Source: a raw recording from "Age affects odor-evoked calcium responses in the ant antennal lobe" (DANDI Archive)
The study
The authors image the antennal lobe of living clonal raider ants (Ooceraea biroi) during odour stimulation, to ask whether odour coding differs between young, nurse-like ants (about two weeks old) and older, forager-like ants (about two months old). Stimuli are five general odorants, two alarm pheromones, or the paraffin oil solvent.

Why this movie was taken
It is one recording of many, a solvent control (paraffin oil alone) in a 16-day-old worker. GCaMP6s, in Orco-positive olfactory sensory axons in the glomeruli, brightens when calcium rises. Right antennal lobe by two-photon; up is lateral, right anterior (possibly rotated or mirrored). Top row: mean of 4 planes 25-70 µm deep; bottom: mean of 4 planes 85-130 µm deep; glomeruli elsewhere are missed. Left: fluorescence, contrast set per row. Right: change from the mean of the first 3 volumes (dark grey none, brighter a rise, black a fall). 40 volumes, 1.21 s apart, 0 to 47.18 s; stimulus triggered 2.4 to 7.4 s, so the third baseline volume falls at about the trigger. Pixels 0.385 µm. Planes were aligned in x and y only: depth shifts can cause flicker or mottling, and bleaching slow dimming.

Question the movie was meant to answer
Does calcium in the glomeruli change when the solvent alone is given, and if so when and where?

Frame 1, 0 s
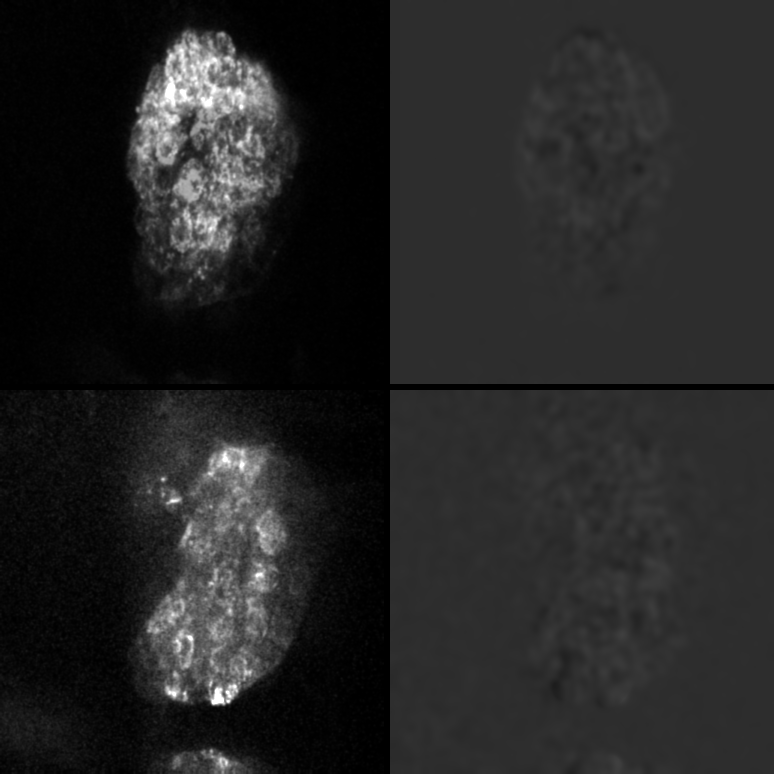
The sensory axons are at rest, carrying only baseline calcium before the solvent arrives. Each olfactory neuron in the antenna sends an axon into the antennal lobe, where axons of neurons that generally share a receptor converge on a glomerulus and pass their signal to projection and local neurons. In other work, an odorant opens receptor–Orco channels, the neuron fires, and calcium enters its terminals. GCaMP6s here reports that presynaptic input, not the output of the lobe.

Resting GCaMP6s fills a tightly packed mosaic of glomeruli in both depth ranges, some with bright rims around dimmer cores, probably because the axon terminals concentrate at the periphery; in hornets, sensory axons enter each glomerulus through its outer rim and spread there like a claw (PMC5469875). Brightness differs between glomeruli, but this could reflect axon density, reporter level or depth as much as resting activity. The densest superficial glomerulus is so bright that the detector probably saturates in part of it, so a further calcium rise there could be missed. The labelled tissue at the medial edge of the deep planes is probably the opposite lobe.

The change maps show only faint, fine mottling, with a slight dark patch posteromedially in the deep planes. Because this volume contributes to its own baseline, near-zero change is expected. Paraffin oil should carry little odour, so the test is whether airflow, valve switching or trace volatiles evoke a glomerulus-shaped rise after 2.4 s.

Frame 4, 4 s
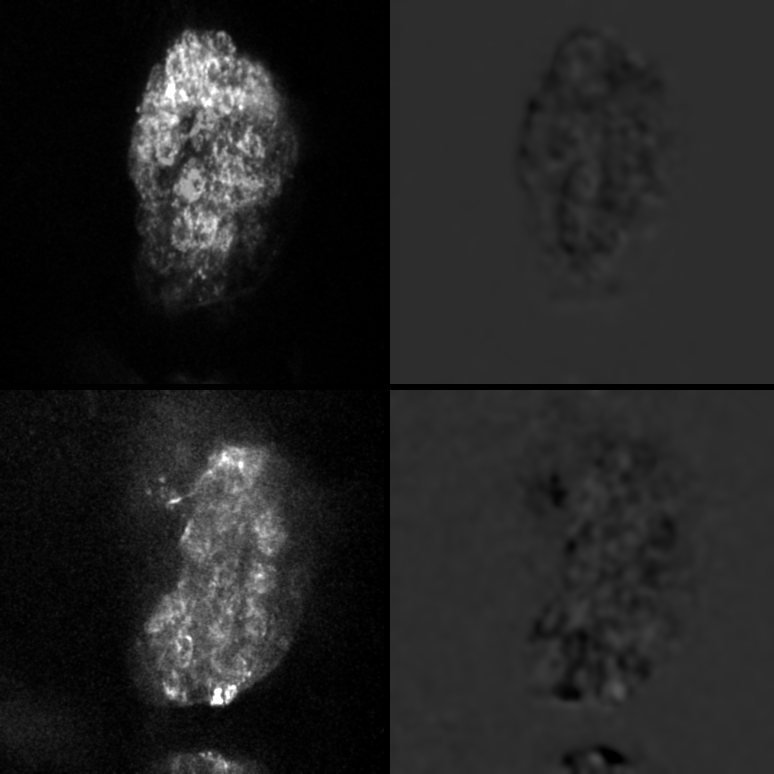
The sensory terminals show no clear calcium response in the first volume after the trigger, about 1.2 s into the nominal stimulus. The change maps stay almost flat through 2 s, then break abruptly into fine, mostly dark mottling, strongest posteromedially in the deep planes and weaker in the superficial ones. No whole glomerulus brightens.

The tissue has probably shifted in depth. In the deep planes the bright glomerular rims blur, and a thin process, perhaps an axon bundle, now links the bright spot beside the posterior lobe to its lateral end. The presumed opposite lobe changes along its edge in the same volume. Suppressed firing or presynaptic inhibition could also lower terminal calcium, but would not darken rims in fragments or bring a new process into view. A glomerulus leaving the imaged planes can also darken whole, so that pattern alone would not prove inhibition.

The ant may have moved in response to the airflow, but a spontaneous movement is equally possible. An odour may not yet have reached the antenna: in this ant's ethanol recording, glomeruli brighten clearly only from 6 s. A later response therefore remains possible.

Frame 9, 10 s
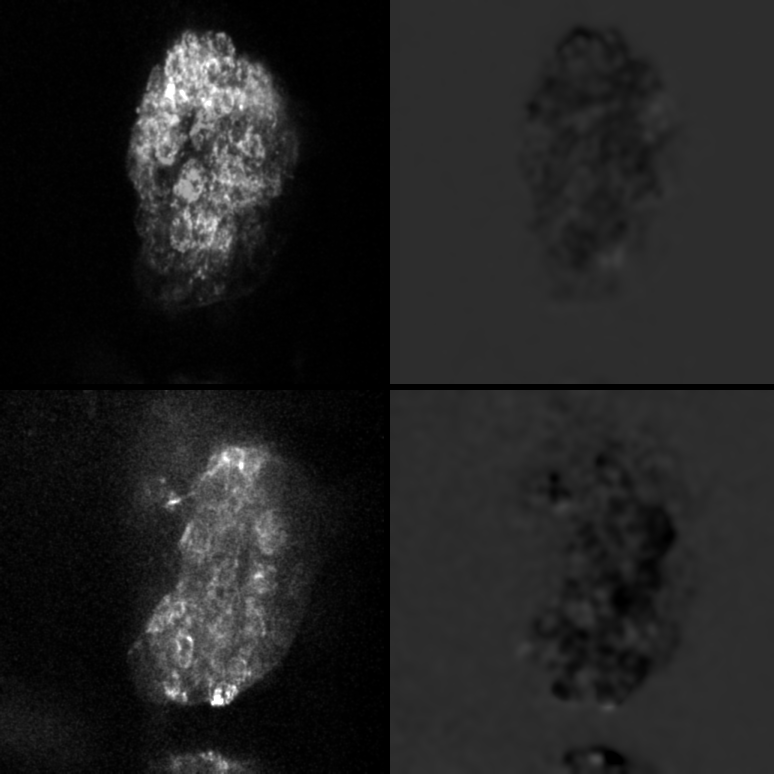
The sensory terminals still give no clear excitatory response, either during the rest of the nominal stimulus or in the first 2 to 3 s after it. The mottling at 4 s largely fades by 5 s, which supports a brief movement. From about 6 s a slower dimming builds in both depth ranges. The superficial glomeruli lose about 7% by 10 s while their pattern hardly changes, which fits bleaching with little movement.

The deep planes lose about 11%, unevenly. The fall is deepest, near 20%, in a glomerulus on the anterior margin and in a patch medial to it. Lower terminal calcium, through less spontaneous firing or presynaptic inhibition, could do this; slow depth drift plus bleaching is at least as likely, since the dark areas are mixed with fragments.

The one distinct rise starts at 5 s on the posteromedial margin of the deep lobe, about 50 to 70% above rest and still there at 10 s. It is a thin streak smaller than a glomerulus, so it is probably a labelled axon moved into view just after the 4 s shift, although a calcium rise in that axon cannot be excluded. A smaller rise, near 10%, appears medially in the superficial planes from about 7 s and does not fill a glomerulus.

For the anterior patches, recovery amid unchanged structure would favour suppression; changing outlines would favour displacement.

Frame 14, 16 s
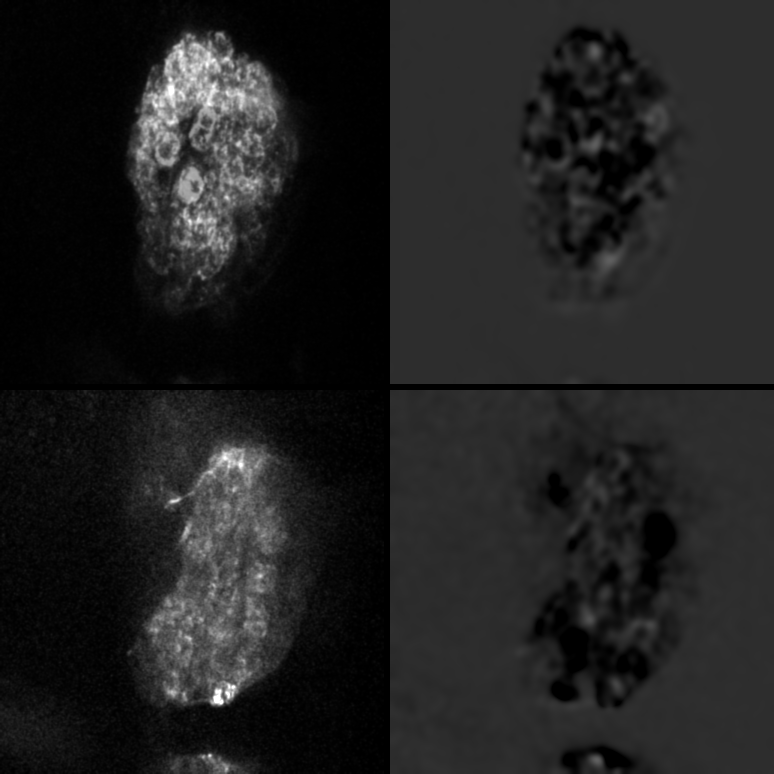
The sensory terminals still show no odour-like calcium rise up to about 9 s after the nominal offset. Instead, the lobe is probably moving in depth, slowly until 12 s, with a clear step at 13 s and another, mainly superficial, at 16 s. By 16 s, several superficial glomeruli have changed from filled patches to rings, including a small one on the anterior margin whose rim brightens from about 13 s, and the gap in the dense glomerulus is sharper. The planes now probably cut through cores poor in labelled axons, which supports terminals concentrating in an outer shell.

In the deep planes, the ringed posteromedial glomerulus fades, leaving a dark patch, the streak that had brightened on the posteromedial margin dims, and the thin lateral process is clearly in view. Bleaching cannot rearrange structure this way. The anterior patch deepens to about 30% below rest without recovery as its glomerular outline dissolves, so local suppression is not excluded but displacement is likelier.

The medial superficial rise jumps to about 40% in the same volume as the 16 s step, still without filling a glomerulus. Its timing fits labelled tissue entering the planes.

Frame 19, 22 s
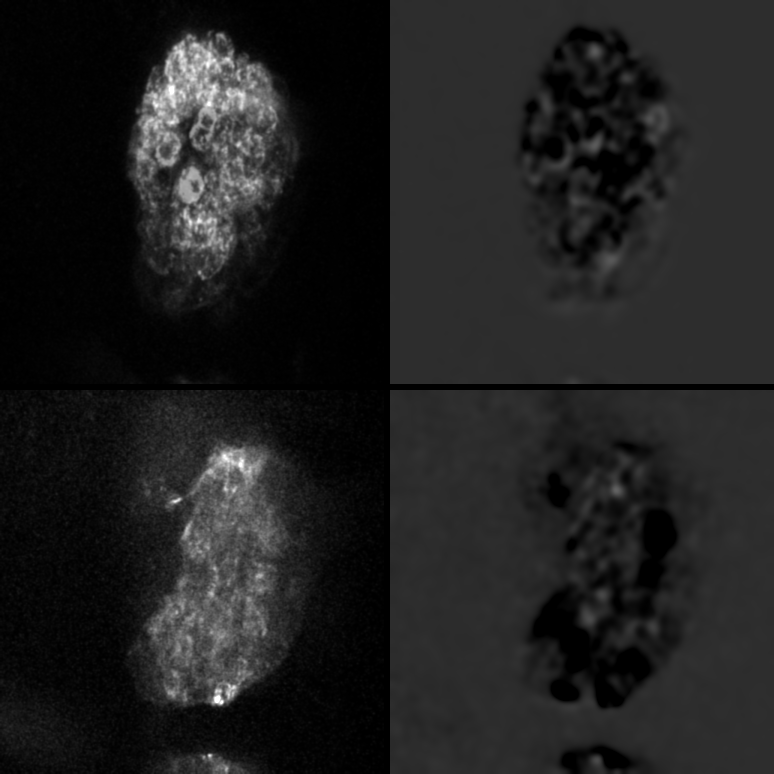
The sensory terminals still show no odour-like calcium rise, now about 15 s after the nominal offset. The lobe has not settled: it springs partly back at 17 s, when mottling in both depth ranges softens, then drifts steadily and by 22 s is at least as far from its starting position as at 16 s. Superficial glomeruli stay ringed and the dense one keeps its gap. This reversal fits movement and not bleaching.

In the deep planes, the loss continues medially. Posteromedial dark patches merge, and the bright cluster at the medial edge dims. Further tilt or sinking could carry these terminals out of the planes; falling calcium cannot be excluded. The anterior patch holds near 35% below rest without recovery, which makes a brief inhibition less likely.

A small rise appears near the lateral end at 19 s, peaks near 40% at about 21 s and eases slightly by 22 s. It is smaller than a glomerulus and begins 12 s after offset, so it is unlikely to be a response to the solvent. Labelled axons shifting into view would explain it, but its quick rise could also be a spontaneous calcium event in a few axons.

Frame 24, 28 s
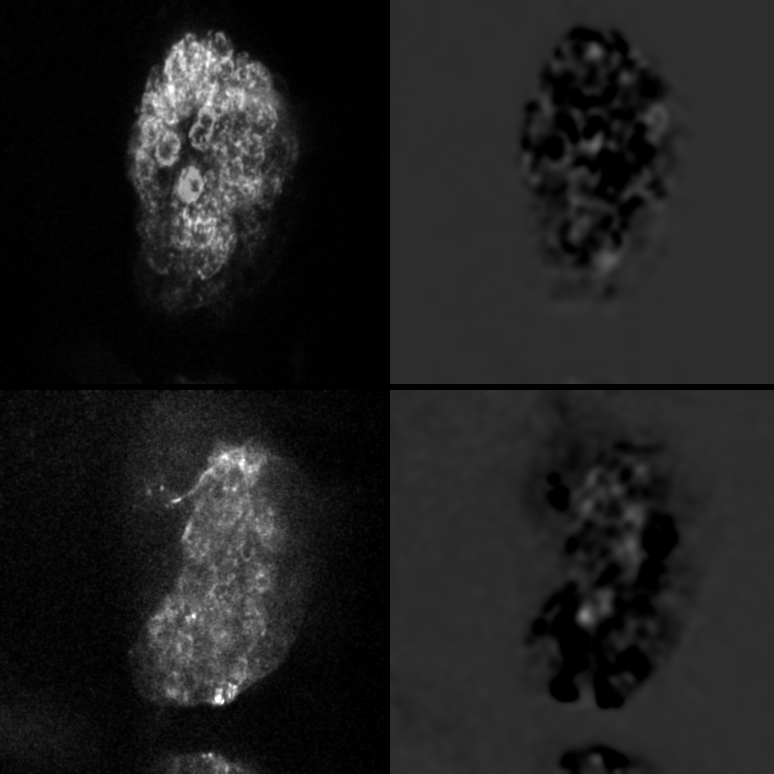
The sensory terminals still give no response that can be tied to the solvent, now about 20 s after the nominal offset. Both depth ranges are probably still creeping to a new depth, gradually and with no abrupt jump.

The clearest change is a compact rise in the medial half of the deep lobe, which had been faint and now strengthens to about 40% by 27 to 28 s. Tiny bright points emerge there, probably labelled axons or terminals entering the planes. A weaker band also brightens just posterior to the dark anterior patch at 27 s. Spontaneous calcium activity is possible, but several small glomerular outlines sharpen at the same time, which favours movement.

The large posteromedial dark patch breaks up along its posterior side from about 24 s, so bleaching alone cannot explain that loss. The anterior patch does not recover. The superficial planes drift too: the medial rise there grows from under 20% to about 40%, and the partition in one double-ringed glomerulus becomes less distinct.

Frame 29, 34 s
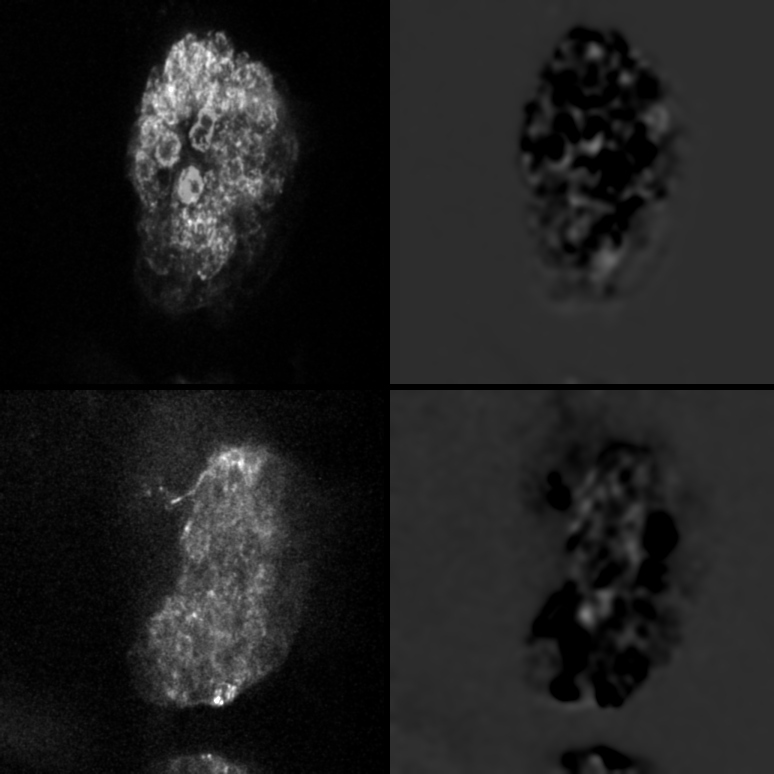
The sensory terminals still show no response to the solvent, now about 27 s after the nominal offset, but the lobe has not stopped moving. It shifts partly back toward its starting depth at 30 to 31 s and is displaced again at 33 to 34 s. The superficial medial rise follows these swings, dropping from about 50% at 29 s to under 30% and returning to nearly 50% by 34 s. A rise that comes and goes with the position of the tissue is probably structure entering and leaving the planes, not firing. Superficial glomeruli keep their rings throughout.

In the deep planes, the compact medial rise stays in place and weakens only slightly by 34 s. Its duration cannot settle its cause: in this ant's recordings with real odours, glomerular signals took about 8 s to more than 15 s to fall by half. Its start well after the solvent and its sharpening with nearby outlines still favour labelled axons in the planes over calcium activity. The posteromedial dark patch, which had been breaking up, fills in again.

The anterior patch remains near 35% below rest, with no sign of recovery from inhibition, leaving displacement the likelier cause, with some bleaching possible.

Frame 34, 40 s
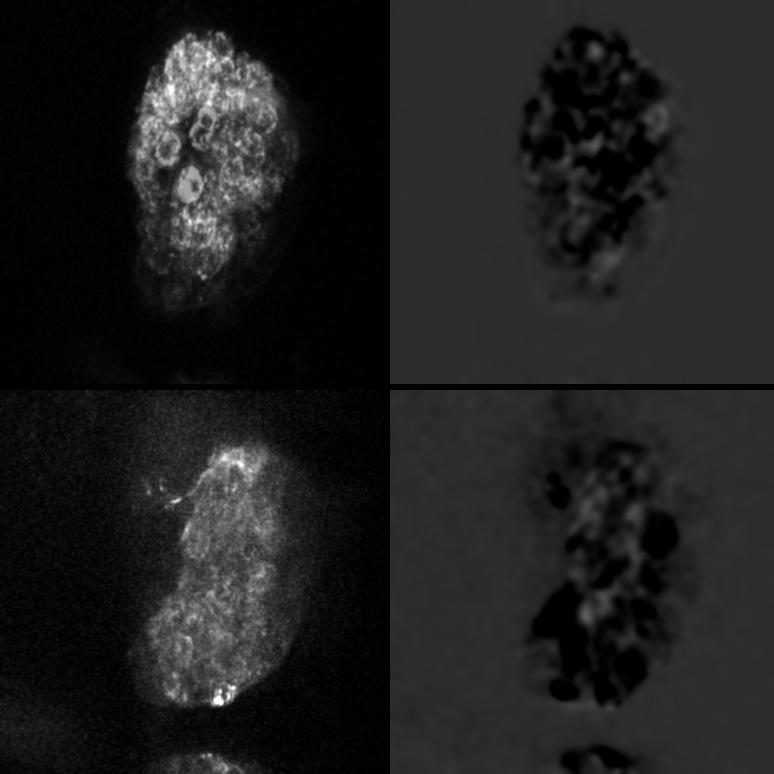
The sensory terminals still show no response to the solvent, about 33 s after the nominal offset, while the lobe keeps swinging in depth: partly back at 35 to 36 s, displaced again at 38 to 39 s, and partly back at 40 s. The superficial medial rise swings with it, from about 15% at 35 s to 60% at 38 s and 25% at 40 s, which again fits tissue moving through the planes.

In the deep planes, the dark patch just medial to the large anterior one shrinks slightly and separates from it by 36 to 38 s. This recovery is only a few per cent, the larger patch stays dark, and structure shifts elsewhere too, so a slight depth change is likelier than release from suppression.

A diffuse, weak rise strengthens along the posterior side of the lateral deep lobe from about 38 s without filling a glomerulus. In the superficial planes, the small ring on the anterior margin stays in view, with a matching ring of increase; terminals in its outer shell are probably within the planes, although a calcium rise there is possible.

The compact medial rise persists, slightly weaker, and the posteromedial patch merely splits and rejoins.

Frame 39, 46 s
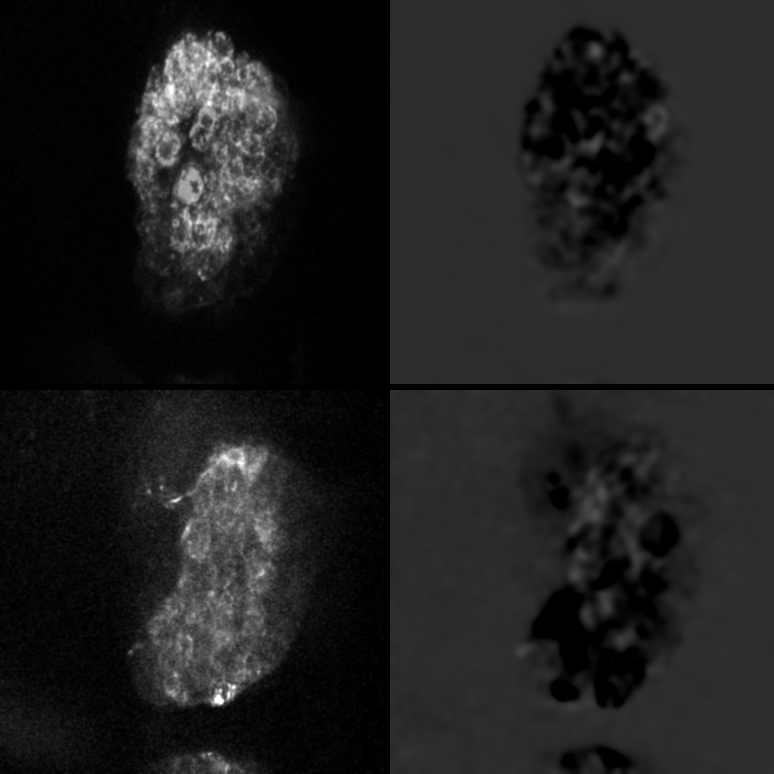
The sensory terminals still show no response to the solvent, about 39 s after the nominal offset, and the late changes again fit shifts in depth. The superficial planes are displaced once more at 41 s, step back at 42 s and then hold; the deep planes follow at 42 to 44 s. At the superficial step a medial cluster of glomeruli resolves into separate rings with dim cores, and the rise just medial to it falls from about 55% to 26%, then to almost nothing by 46 s, as expected if the planes now cut these glomeruli at another level.

In the deep planes, the thin streak on the posteromedial margin, seen from 5 s to about 13 s and then lost, returns at 42 to 44 s and stays. Its return without any stimulus supports reading its first appearance as movement rather than a response to the solvent. The compact medial rise almost disappears, while dark patches near the medial edge merge.

The large anterior patch recovers gradually from about 41 s, from near 35% to 24% below rest, as its glomerular outline reappears. Bleaching would not reverse, and this recovery is very late for solvent-evoked inhibition, so displacement remains likelier. Weak or brief responses hidden by movement, or in unsampled glomeruli, cannot be excluded.

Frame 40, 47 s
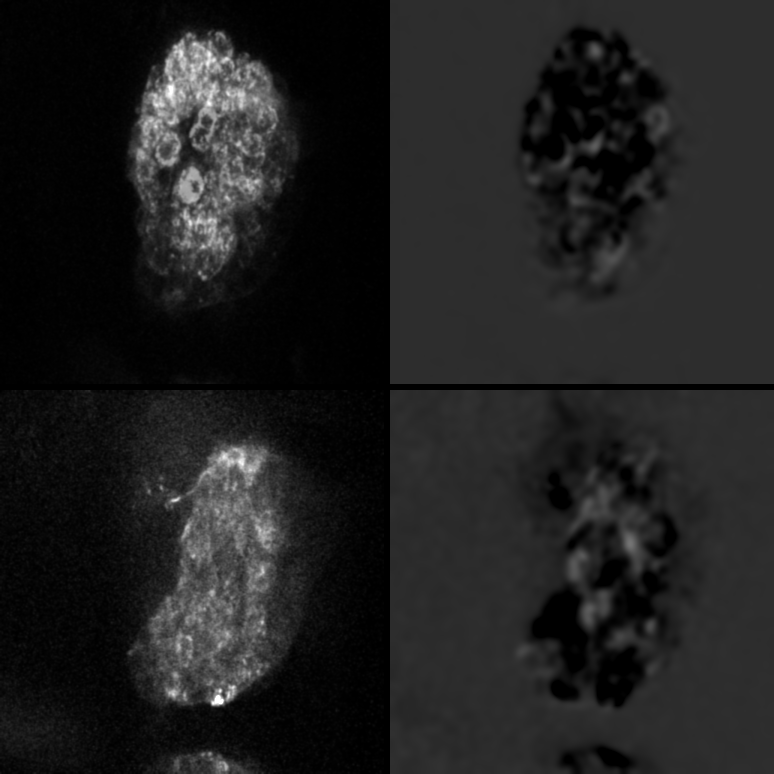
The sensory terminals end the recording without a response that can be tied to the solvent, about 40 s after the nominal offset. In the last volume, the lobe probably shifts in depth once more, as both depth ranges change within 1.2 s. In the superficial planes, the medial glomeruli that had resolved into rings look filled again, and the weak rise beside them returns, partly reversing the 42 s change.

The deep planes brighten by about 6% overall. Several small rises strengthen, the brightest being a band about 50% above rest just posterior to the large anterior patch. That patch recovers to within about 13% of rest, and the ringed posteromedial glomerulus that faded by 16 s is visible again, so glomeruli lost earlier are coming back into the planes. Late spontaneous calcium activity could brighten terminals, but would not restore old outlines while another on the posterior margin blurs, and no later volume can show whether these rises decay. The posteromedial losses ease but remain.

Paraffin oil therefore evoked no detectable glomerulus-shaped rise here; small responses could be hidden by movement.

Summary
Olfactory sensory neurons send axons from the antenna to glomeruli, where their terminals excite projection and local neurons. In other work, odorants open receptor–Orco channels, the neurons fire and calcium enters the terminals, so GCaMP6s here reports input to the lobe. At 0 s the resting terminals outline a packed mosaic of glomeruli. No whole glomerulus brightens during the nominal stimulus (2.4 to 7.4 s) or in the seconds after it.

Instead, the lobe probably moves in depth. Abrupt mottling appears at 4 s and largely fades by 5 s. From 6 to 10 s both depth ranges dim, evenly in the superficial planes and unevenly in the deep ones, most in an anterior glomerulus. Steps at 13 and 16 s turn several superficial glomeruli from filled patches into rings, still present at 28 and 40 s. From 29 to 42 s the lobe swings back and forth, and a medial superficial rise waxes and wanes with it. A compact medial rise in the deep planes, strongest at 27 to 29 s, has nearly gone by 44 s. Further shifts come at 42 to 44 s and at 47 s. Bleaching probably adds to the dimming.

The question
The movie answers the question partly. Paraffin oil evoked no detectable glomerulus-shaped calcium rise during or soon after the stimulus: the volumes from 4 to 10 s show mottling and dimming, but no glomerulus lighting up. The same ant gives clear signals to real odours: whole glomeruli brighten from 6 s with ethanol and from about 7 s with an alarm pheromone, so a response that large would have shown here. Another young worker given the solvent also showed only dimming and mottling. This fits the low odour expected of a solvent. One thin streak on the posteromedial margin brightened at 5 s, but it returned at 42 to 44 s without a stimulus, so it is probably an axon shifting into view. The later rises, such as those at 28 and 47 s, come too late to tie to the stimulus and accompany structural change.

A decrease is harder to judge. The deep anterior dimming begins near 6 s, reaches nearly 40% and reverses to about 13% below rest between 41 and 47 s, as the glomerulus reappears. Bleaching would not reverse and brief inhibition should have ended far sooner, so displacement is likelier. Weak or brief responses hidden by movement, in the saturated dense glomerulus or in unsampled glomeruli, cannot be excluded.

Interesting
1. Several superficial glomeruli show bright rims around dim cores (28, 40 s). Sensory terminals may occupy an outer shell, leaving the core to other neurons; in hornets, sensory axons penetrate the outer rim of each glomerulus (PMC5469875). One glomerulus instead looks nearly solid with a dark gap, but detector saturation there may hide its texture. I am fairly confident of the rings, less so of the cause. High-resolution stacks at lower laser power, co-labelling synapses and projection neurons, would test it.

2. A thin process joins the lateral end of the deep lobe to a bright spot beside it (10, 28, 47 s). It may be a bundle of Orco-positive axons entering a separate target or bypassing the lobe. I am confident it is labelled, but unsure of its identity. Tracing it in a continuous stack, or after dye-filling the antennal nerve, would show where it goes.

3. The first probable movement falls just after the trigger (4 s), before odour signals appear in this ant's other recordings. Airflow might evoke a reflex: in honey bees, clean air alone excites some glomeruli and inhibits others (PMC8691435). But the lobe also swings repeatedly without a stimulus (29 to 42 s), perhaps through muscle or haemolymph pumping, so the timing may be chance. Confidence is low from one event. Filming the ant across repeated air, solvent and no-air trials, with faster volumes, would test it.

